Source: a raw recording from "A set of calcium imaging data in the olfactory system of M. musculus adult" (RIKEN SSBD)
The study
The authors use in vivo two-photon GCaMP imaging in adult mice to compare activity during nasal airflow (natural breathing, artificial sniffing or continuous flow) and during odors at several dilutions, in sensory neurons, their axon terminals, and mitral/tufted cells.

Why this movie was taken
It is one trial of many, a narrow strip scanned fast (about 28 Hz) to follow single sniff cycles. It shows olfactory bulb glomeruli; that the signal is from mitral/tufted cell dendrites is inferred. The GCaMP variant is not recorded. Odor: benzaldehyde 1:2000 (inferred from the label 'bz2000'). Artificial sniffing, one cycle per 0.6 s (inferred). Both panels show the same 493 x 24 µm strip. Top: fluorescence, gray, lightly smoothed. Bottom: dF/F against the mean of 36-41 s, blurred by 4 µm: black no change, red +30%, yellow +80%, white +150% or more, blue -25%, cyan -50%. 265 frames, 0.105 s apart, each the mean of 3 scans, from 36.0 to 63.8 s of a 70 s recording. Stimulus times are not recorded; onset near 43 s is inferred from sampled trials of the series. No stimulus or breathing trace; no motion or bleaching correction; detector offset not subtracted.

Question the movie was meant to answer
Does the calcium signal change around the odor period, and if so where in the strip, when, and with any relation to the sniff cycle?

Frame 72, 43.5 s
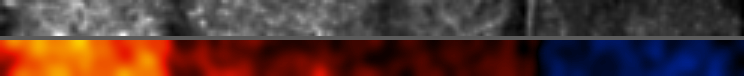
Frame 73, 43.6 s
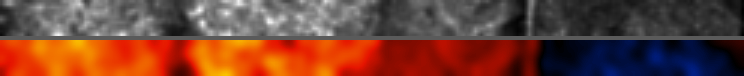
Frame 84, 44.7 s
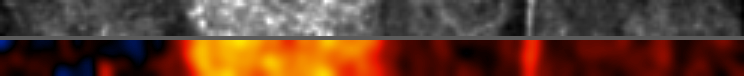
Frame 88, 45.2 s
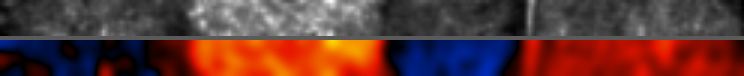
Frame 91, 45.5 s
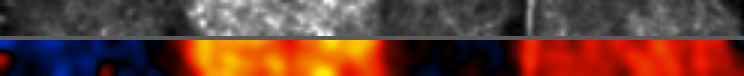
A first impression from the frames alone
A single odor surge switches a glomerulus off: pulses vanish and calcium stays below baseline for about 16 s, outlasting the odor. Seen: the tufts pulsed weakly with each sniff before odor, then rose about 50% within 0.2 s at 43.3-43.5 s. They were back at the mean by about 44.8 s and fell about 14% below it by 47 s. They stayed flat there after the wide glomerulus emptied (about 56 s) and began to rise only after about 62.8 s. The earliest responder is thus the first to fall silent and the last to recover. Inference: its receptor may be the most benzaldehyde-sensitive, with axons driven into adaptation or depolarization block. Presynaptic GABA-B/dopaminergic inhibition or tuft inhibition could look the same. Losing the airflow pulses as well suggests the mechanical and odor drives share the silenced step. Focus drift could add to the low level, but would not easily remove the pulses while neighbours keep theirs.

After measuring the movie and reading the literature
Odor burst silences one glomerulus for 16 seconds
In one recording of a mouse's smell center, one of four odor-processing units gave a single burst to benzaldehyde, then lost nearly all its sniff-by-sniff pulses and stayed about 27% below its resting signal for some 16 seconds; why it did so was not tested.

The cause is not tested: no sensory-input imaging, no other dilution, no odor repeat and no drug block are available. What follows is one event, in 1 of 4 glomeruli of 1 odor trial, absent in 0 of 4 glomeruli of the one airflow trial (that is, none of the four showed it).

Before odor, the first glomerulus (G1) pulses once per 0.6 s sniff with 8% amplitude. At 43.4-43.5 s its fluorescence doubles. It decays with tau 0.9 s, crosses baseline near 45 s and settles at 0.73 of rest, below the lowest pre-odor trough of 0.89. It stays below 0.8 for 16.8 s, begins to rise at about 62-63 s and has not recovered when the movie ends.

Pulses fall by more than 90%. They are not strictly zero: 0.56% remains during odor, just above the off-frequency maximum of 0.42%; afterwards 0.43% is within noise. Injected 1-2% pulses are recovered. I first took the residue for light from G2, but it does not grow toward G2 and is largest at the far left edge, so its source is unknown.

A low level alone is not special. G3 falls to about half after the odor, and G4 drops below 0.8 for 5.5 s in the airflow movie, but both keep pulsing. Only G1 loses level and pulses together. Texture is kept and motion is about 0.2 native pixel. Three-scan averaging and the baseline window could not erase a 0.6 s rhythm that survives in G3 and G4; the excerpt does hide the end of recovery.

I lean to lost sensory drive (about 50%): receptor neurons overstimulated by benzaldehyde adapt or stop spiking, removing odor, airflow and tonic input. In PMC8059884, the nearest paper opened, suppressed M/T calcium nearly always goes with suppressed glutamate input, and inputs adapt more at higher concentration. Against this, receptor neurons that fell silent after a burst in PMC7198493 lacked OMP, while normal ones kept firing, and PMC8474650 finds stable input with adapting output. G1's decay is also slower than others here, and its high affinity is inferred from a short lead only. Inhibition within the bulb (about 38%) fits PMC11908152. G1 stays down after G2 has emptied and G3 is spared, which argues against simple inhibition from G2, not against inhibition confined to G1.

Whether silence outlasts the odor is uncertain, because G4 remains raised to the end. The likely source (Iwata et al. 2017) could not be read. Adaptation and biphasic responses are known; left as new is the joint, long loss of level and airflow pulses, seen once.

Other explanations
1. Inhibition within the bulb (about 38%): presynaptic GABA-B/D2, or inhibition of the tufts. For: G2 and G4 are active; PMC11908152 (includes benzaldehyde) ties sensitive M/T glomeruli to falling responses at higher concentration and explains it by inhibition. Against: G1 stays down about 5-6 s after G2 is back at baseline; G3, also next to G2, keeps pulses. Neither excludes strong inhibition confined to G1.
2. Postsynaptic after-hyperpolarization or M/T depolarization block (about 9%). For: burst precedes silence. Against: block should hold calcium up, and 16 s is long (inference).
3. Focus, motion, bleaching, blood volume or processing artefact (about 3%). Averaging 3 scans samples every 0.105 s, far faster than the 0.6 s cycle, and the same processing leaves pulses in G3 and G4 and in G1 before odor. The dF/F baseline window scales the level but cannot remove pulses. The excerpt (36.0-63.8 of 70 s) hides the end of recovery and any earlier drift. Against focus and motion: checks.

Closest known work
Nearest: PMC8059884 (opened). Glutamate onto M/T tufts changes from sustained to strongly adapting at higher concentration; 3.5% (26/748) of pairs are biphasic; suppressed calcium goes with suppressed glutamate. Differs: 2-4 s odors, and the passages read show no near-total loss of airflow pulses lasting many seconds. What is left as new: that joint, long loss in one glomerulus, seen once.
PMC11908152 (opened): sensitive M/T glomeruli are non-monotonic, explained by inhibition; passages read do not treat airflow pulses.
PMC7198493 (opened): receptor neurons silenced after a burst, to odor or mechanical stimuli; OMP-deficient cells only.
PMC4585128 (opened): 30 s odor lowers later glomerular responses for minutes, attributed to periphery; tests later odors, not pulses.
PMC8474650 (opened): repeated odor lowers M/T output with stable input; supports the rival.
PMC13116878 (opened): basal glomerular activity partly driven by airflow-evoked receptor neuron firing.
PMC8369031 (opened): review, singles out Lecoq 2009 (not opened) as the exception to mainly monotonic, tonic presynaptic responses.
PMC5890244, PMC6397952, PMC3610170, PMC7335155 (opened): inhibitory, adapting or antagonistic responses; passages read do not show this event.

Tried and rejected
Focus, motion, saturation, clipping and repeated frames as causes. Pulses present but undetectable: rejected down to about 1% by injection. Pulse loss from a failed sniff: G3 and G4 keep pulsing. Only some tufts silenced: all interior sub-regions fall. My own first reading that the residual odor-period pulses are light scattered from G2 is withdrawn: the residue does not grow toward G2 and is largest at the far left edge. My reading that the decay is passive after the first sniff or two is weakened by faster decays elsewhere. A G2 peak-decay fit was unconstrained and not used.

